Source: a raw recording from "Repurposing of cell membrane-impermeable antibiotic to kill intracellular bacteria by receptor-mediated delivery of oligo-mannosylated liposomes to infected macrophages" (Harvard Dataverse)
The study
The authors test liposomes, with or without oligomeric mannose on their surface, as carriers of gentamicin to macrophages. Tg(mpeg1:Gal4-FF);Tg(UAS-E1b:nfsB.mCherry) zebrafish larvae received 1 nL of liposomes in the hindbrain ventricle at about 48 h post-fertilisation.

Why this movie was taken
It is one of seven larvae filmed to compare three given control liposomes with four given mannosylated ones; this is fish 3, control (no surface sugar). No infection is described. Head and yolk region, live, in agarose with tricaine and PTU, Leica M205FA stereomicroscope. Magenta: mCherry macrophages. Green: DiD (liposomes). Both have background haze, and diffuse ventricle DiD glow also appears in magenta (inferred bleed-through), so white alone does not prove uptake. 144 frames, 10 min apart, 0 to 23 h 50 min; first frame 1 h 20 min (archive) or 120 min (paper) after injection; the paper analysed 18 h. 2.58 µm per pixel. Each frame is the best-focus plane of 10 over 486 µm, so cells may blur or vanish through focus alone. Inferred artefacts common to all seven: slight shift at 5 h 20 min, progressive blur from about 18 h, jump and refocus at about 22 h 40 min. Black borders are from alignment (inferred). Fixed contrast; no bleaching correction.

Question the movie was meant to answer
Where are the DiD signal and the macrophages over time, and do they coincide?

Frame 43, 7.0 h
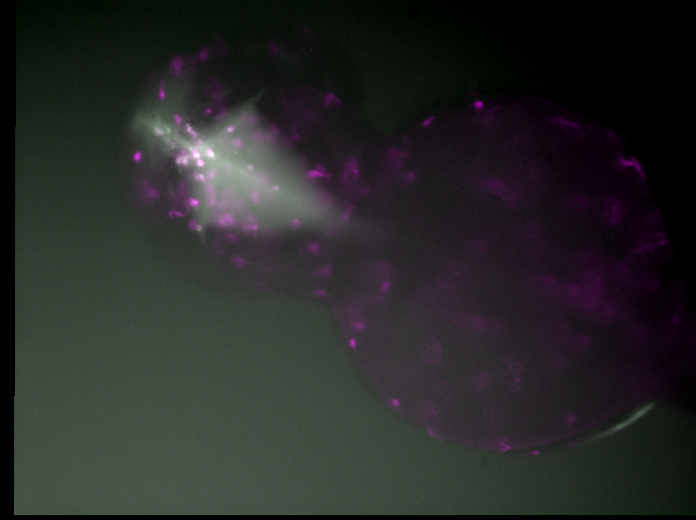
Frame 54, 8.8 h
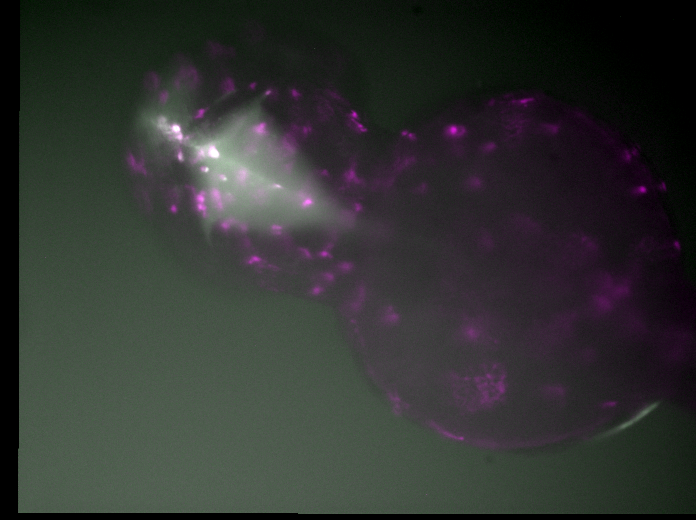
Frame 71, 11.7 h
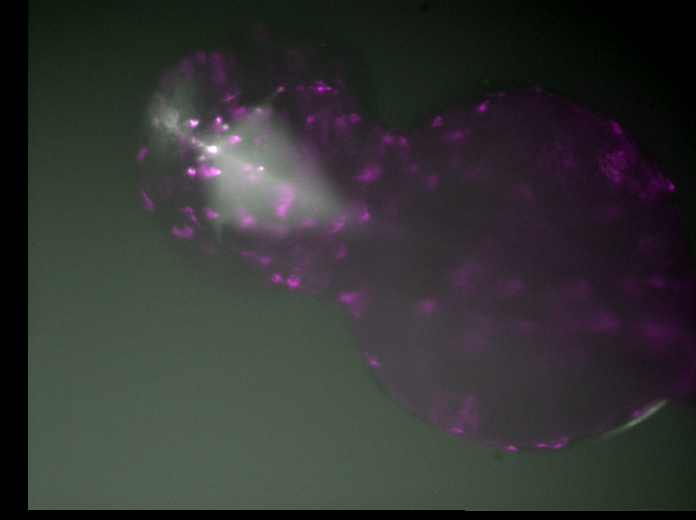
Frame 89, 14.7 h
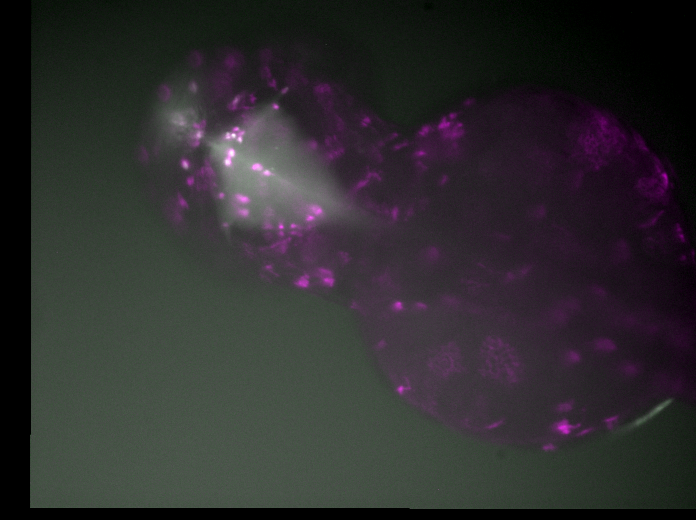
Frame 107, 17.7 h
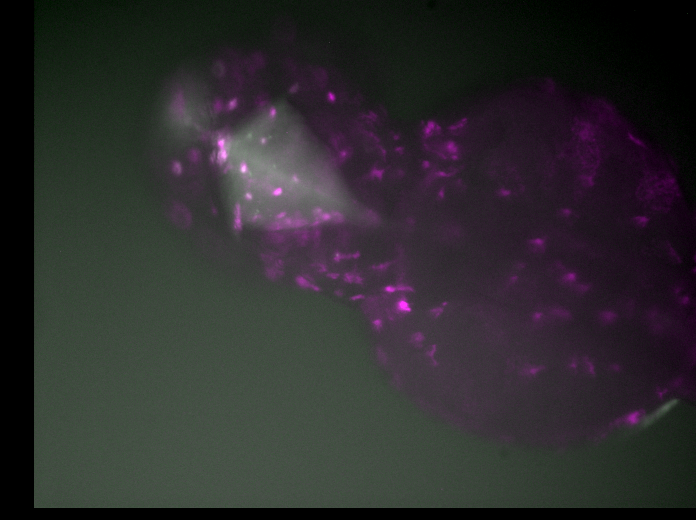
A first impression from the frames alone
Double-positive bodies gather, scatter and regather at the same front-midline site. Seen: a cluster by 7 h, condensed at 8.2 to 8.8 h, dispersed by 14.7 h, compact again at 16.7 to 18.3 h, and present after refocusing at 22.8 to 23.8 h. Inference: a fixed local feature may attract or trap cells, such as a narrow passage between ventricles, a settling site for liposomes, an access route or the puncture wound. Recurrence at one site is harder to explain by random crawling.

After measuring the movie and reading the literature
Macrophage-liposome spots favour front of brain cavity
In 6 of 6 zebrafish larvae measured, spots carrying both macrophage and liposome signal were denser at the front midline of the injected brain cavity than its area predicts, but that exact point was never the single densest place, and in the one larva where spots seemed to leave and return, this was not distinguished from chance movement and focus changes.

The controls needed to name a cause are missing: no sham-injected or uninjected fish, no documented puncture site, no cell tracking and no raw z-stacks. What follows is a place preference, with its cause untested.

Spots carrying both macrophage and liposome signal are unevenly spread in the injected hindbrain ventricle. At its front midline, where the dye outline narrows towards the midbrain, double-positive area between 6 and 18 h exceeds area expectation in 6 of 6 larvae, 1.7 to 4.2 times, and still 1.3 to 3.3 times at the least favourable landmark placement. Both liposome types are included. The exact point is the densest of 81 windows in none of the six; the bias is to the front part of the ventricle, and other windows exceed it at times in fish 1, 2, 5 and 7.

In fish 3 the signal is high at 6-9 h, lower at 9.5-12 h, highest at 12.5-14.5 h, low at 15-16 h and up again at 16.5 h. The claimed dispersal by 14.7 h does not match this measure. One compact clump is plain, assembling between frames 96 and 100 and lasting about two hours; the earlier condensed state is largely one or two bright bodies. With about four bodies present, the spread in counts (variance/mean 0.47) lies within that of control windows (0.30-0.68), and signal has no memory at two hours. This weak test does not show recurrence beyond chance, nor prove random crawling.

Imaging contributes. Each frame is one automatically chosen plane. In fish 3 the signal follows sharpness (r=0.51), vanishes with blur, and jumps in 5 of 6 fish across the shared shift just before the stated onset. A plane that favours this site's depth could itself yield an excess; that cannot be excluded here. Discrete moving bodies and the excess after refocusing argue that it is not all optical.

Dye structure is already 2.7-3.5 times concentrated at the site in the first two hours in fish 1-5, so the simplest inference is that cells there are more often double-positive because more dye lies there. Against this, fish 7 starts without any excess and builds it late, and macrophages themselves are enriched at most times in fish 1-4 (1.0-3.0). Clumps also form deeper in the ventricle, and the brightest is usually away from the site in every fish.

The record does not mention this and the paper could not be read. The nearest paper opened, PMC7390642, counts macrophages drawn to the injected ventricle; only the position within the ventricle is added here.

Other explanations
1. Imaging: autofocus selection, bleed-through, saturation (about 18% as whole cause). Accounts for loss at 20-22.5 h, may account for the shared jump at f33, and r=0.51 with sharpness in fish 3. A best-focus plane that favours A's depth would also create an excess; not testable without raw stacks. Against: discrete bodies moving in red, excess in fish 2 although r=-0.18, excess again after refocus. Saturated green at A is 15% in f1 but about 1-2% from f32 in fish 3. 
2. Fixed anatomical bottleneck or entry route independent of liposomes (about 12%): A is where the dye outline narrows towards the midbrain and macrophages are enriched too; untested without uninjected fish. 
3. Puncture wound (about 5%): not documented. A dye trail leaves a lateral corner in fish 1, possibly its track (inference), yet A is enriched 2.4x there. 
4. Transient macrophage aggregation, swarm-like or round a dying cell (about 5% for the place bias; likelier as a reason for single clumps): clumps appear and loosen elsewhere in the ventricle in fish 1 and 2. The brightest clump lies within 65 µm of A in 2, 20, 18, 18, 10, 11 of 72 frames in fish 1, 2, 3, 4, 5, 7, against 5-7 expected by area: above expectation in 5 of 6, below in fish 1; frames are not independent, and in most frames of every fish it is elsewhere.

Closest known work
Nearest opened: PMC7390642 (passages). Same: the same macrophage reporter, hindbrain-ventricle injection, macrophages counted at the site against mock injection. Different: Toxoplasma at 3 dpf; no position within the ventricle in the passages read. Left as new: only the front-midline bias of DP liposome-macrophage signal, 6 of 6 fish. 
PMC2525818 (passages opened): hindbrain roof tela choroidea reorganises over 48-144 hpf, with GFP-positive cells 'patrolling' the roof border; not identified as macrophages in what I read. 
PMC12344991 (passages opened): zebrafish ventricles joined by ducts, with partly compartmentalised flow and larger particles more easily confined; no macrophages or liposomes in the passages read. 
PMC4992281 (passages opened): bacterial hindbrain-ventricle injection at 2 dpf with phagocyte time-lapse; no such site in the passages read. 
PMC9503817 (not opened; abstract opening): macrophages aggregate in a honeycomb on punctured larval brain; nearest for the clumping itself. 
PMC4915066 (not opened): CSF movement between ventricles. PMC8298094 (not opened): neutrophil, not macrophage, swarms.

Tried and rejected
Automatic registration mis-tracked over the refocus, so hand landmarks at six keyframes were used; no second observer. Raw DP counts were already enriched in early frames, partly bleed-through, so bleed was subtracted. 'One special point' rejected: A is densest in 0 of 6 fish. 'Regathering beyond chance' not supported, though the test is weak; no simulation of crawling cells and no tracking was done, so random crawling is not proved either. The 'mac' ratio in a check is faulty and unused. Part of the a check output (fish 5 after f12, fish 7) was cut; only DP values for those two were recovered, in a check.

